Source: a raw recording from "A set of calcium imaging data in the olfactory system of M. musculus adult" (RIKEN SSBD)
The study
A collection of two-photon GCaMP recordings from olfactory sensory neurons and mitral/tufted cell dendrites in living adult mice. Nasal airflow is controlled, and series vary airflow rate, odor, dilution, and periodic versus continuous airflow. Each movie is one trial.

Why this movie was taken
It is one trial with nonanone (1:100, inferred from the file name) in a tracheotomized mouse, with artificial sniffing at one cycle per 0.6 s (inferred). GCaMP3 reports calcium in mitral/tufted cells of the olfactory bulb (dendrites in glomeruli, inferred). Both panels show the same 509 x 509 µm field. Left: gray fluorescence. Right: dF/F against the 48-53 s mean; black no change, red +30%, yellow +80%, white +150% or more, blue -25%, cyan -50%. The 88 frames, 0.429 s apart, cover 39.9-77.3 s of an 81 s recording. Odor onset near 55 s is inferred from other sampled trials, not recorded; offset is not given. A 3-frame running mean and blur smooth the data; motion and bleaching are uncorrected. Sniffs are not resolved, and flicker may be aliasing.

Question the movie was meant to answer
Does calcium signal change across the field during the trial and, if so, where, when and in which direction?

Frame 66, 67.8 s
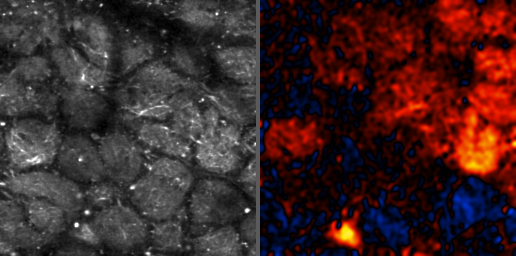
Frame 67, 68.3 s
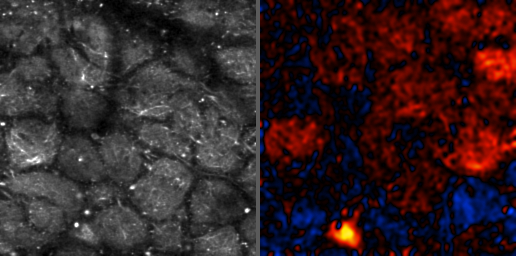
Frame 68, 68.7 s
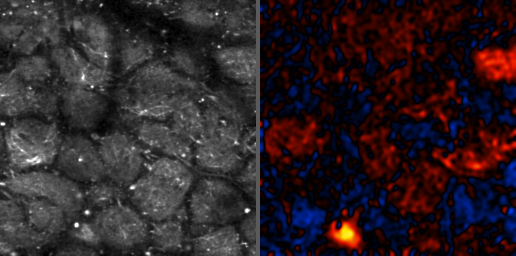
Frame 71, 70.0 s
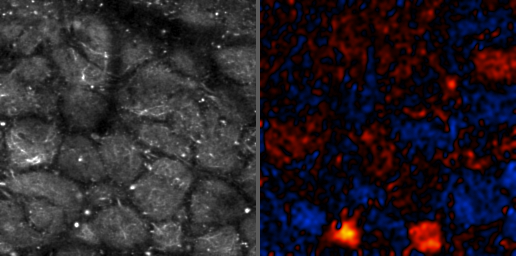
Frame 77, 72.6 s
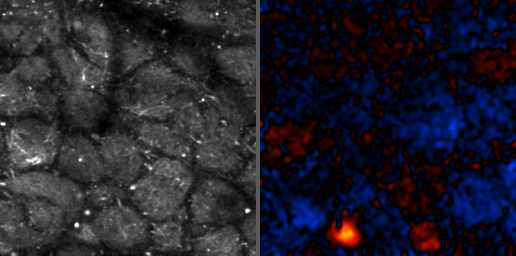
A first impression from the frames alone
One small glomerulus outlasts the presumed odor by almost 10 s. Seen: it stays near 75-90% while most others collapse at 67.8-68.7 s, falls to about 45-50%, regains about 10 points near 72.6 s, and is still raised at 77.3 s. Established: a GCaMP3 tail usually lasts about a second, and slow clearance alone would not give a secondary rise. Inference: continuing input from odor lingering on sensitive receptors, or self-sustained tuft activity, is likely.

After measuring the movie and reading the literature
One small glomerulus stays active after odor offset
In one mouse trial, one of 40 responding spots in the olfactory bulb kept a strong calcium signal for at least 9 seconds after most others had returned to baseline together; slow after-responses like this are known, and this movie cannot show the cause.

Odor enters the olfactory bulb through glomeruli, each fed by one receptor type and read out by mitral and tufted dendrites. The tests that would give the cause of this finding (sensory axons, dose series, repeats, a measured odor trace) could not be run, so the cause is open.

What is seen: many regions brighten at about 55 s and most fall together near 68 s (median half-fall 68.3 s). That shared fall is the only evidence for odor offset, which was not recorded. One small spot at lower left, about 41 µm across, does not follow. Its dF/F is 0.77 at 67.4 s, 0.42 at 71.7 s, 0.52 at 72.6 s and 0.37 at 77.3 s, against a baseline SD of 0.014. It is the only one of 40 automatically outlined responding regions above 0.3 (gray dF/F) after 75 s, and the only one of 28 with a clear plateau that keeps more than 30% of it. It is not the only tail: two other regions exceed 0.15, and two weakly responding glomeruli were also raised for some seconds. Motion correction leaves the tail unchanged, the surrounding ring gains only 0.055, and a 1.3 s running mean cannot make a tail of 9 s (last point inferred). Its end falls outside the movie.

The first reader's observation is confirmed; its interpretation goes further than the data. The secondary rise is real, appearing in every half of the spot, and argues against a smooth single decay. But rises as large occur while odor is presumed on, at 65.7 and 67.4 s, so it is part of a slow wobble in this glomerulus and fits fluctuating input as well as self-generated activity. Early onset was a possible sign of sensitive receptors holding odor. That prediction failed: of six regions already up at frame 37, only this one has a tail, and across sampled patches the correlation runs weakly the other way.

I favour continuing sensory or glutamatergic drive at about 50%, self-sustained tuft activity at 27%, release from inhibition at 12%.

Tails of this kind are published. PMC8059884 describes glutamate signals on mitral/tufted dendrites that return slowly to baseline after odorant offset, specific to glomerulus and odorant and matched by calcium. PMC13066794 describes persistent, mostly inverted, post-odor patterns in awake mice. What remains new is one more example, in one trial. The record is silent on it, and the source paper was not found. Axon imaging of the same glomerulus, across dilutions with a measured odor trace, would decide between input and tuft.

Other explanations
1. Self-sustained tuft or mitral/external tufted activity (~27%). For: PMC8578712 says metabotropic glutamate receptors are implicated in prolonged odorant-evoked mitral responses. Against: nothing here separates it from input; the secondary rise is not decisive.
2. Release from inhibition or network after-image (~12%). For: the square glomerulus rises at ~70 s after a dip, 14 of 40 regions end below -0.05, and spot and upper-right wobbles are anticorrelated after 70 s (r -0.83, few independent points). Against: the spot declines rather than switching on at offset.
3. Slow calcium clearance or local indicator kinetics (~8%). For: one exponential, tau 11.5 s, follows the trend (residual SD 0.08). Against: structured residuals with rises, and the same spot loses nearly half its peak within ~7 s while odor is presumed on.
4. Odor stayed on and the others adapted (~2%; offset is not recorded). Against: the synchronous fall near 68 s.
5. Motion, bleed, bleaching, clipping or averaging (<1%). Against: checks.
Sniff aliasing concerns only the wobble: a 0.6 s cycle at 0.43 s frames predicts ~1.5 and 3.0 s, not the ~4-5 s seen, but the sniff period is itself inferred, so this is not excluded for the wobble.

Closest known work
NEAREST OPENED: PMC8059884 (passages read). SAME: glomerulus- and odorant-specific responses at M/T dendrites, including prolonged increases returning slowly to baseline after offset, with matching glutamate and calcium. DIFFERENT: glutamate sensor, other odors, 2-8 s odor. LEFT AS NEW: only one more example, for nonanone with GCaMP3, with a tail of at least 9 s and slow rises within it; I saw no such duration in the passages read.
PMC13066794 (passages): SAME - M/T glomerular patterns persist several seconds after odor. DIFFERENT - awake mice, GCaMP6f, mainly inverted OFF patterns.
PMC8578712 (passages): discusses prolonged odorant-evoked mitral responses and metabotropic receptors; no matching tail in passages read.
PMC6175855 (passages): SAME - a few mitral and many interneuron signals outlast stimulation. DIFFERENT - optogenetic drive; glomerular neuropil follows the stimulus closely.
Not opened: Matsumoto 2009 (odor-induced persistent mitral discharge) and Patterson 2013 (odor afterimage; not in the open collection), known only as titles in PMC8059884's references.
Opened, no matching passage: PMC9352350 (19), PMC8275716 (21), PMC3610170 (22), PMC4585128 (25), PMC5951802 (26), PMC11908152 (28), PMC3578271 (30).

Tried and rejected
Motion: shift simulation gives ~2% at the measured drift, 6% at 1.5 px; motion-corrected trace keeps the tail. Saturation or clipping: at most ~1% of disc pixels in the frames checked, and the gray panel has the same shape. Background spread: annulus +0.055. Bleaching: whole-field brightness within ~3%. High sensitivity read from onset as predictor of a tail: came out against, 1 of 6 early regions and rho +0.35. Secondary rise as proof of renewed drive: rejected, equal rises occur before offset. Bright-dot probe at the spot's edge rose with it, so it is not an independent control. Field-wide count of post-offset rises: uninformative, 33 of 427 sites after offset against 23 of 427 in baseline. High-pass comparison at 40-54 s discarded: contaminated by the odor step.

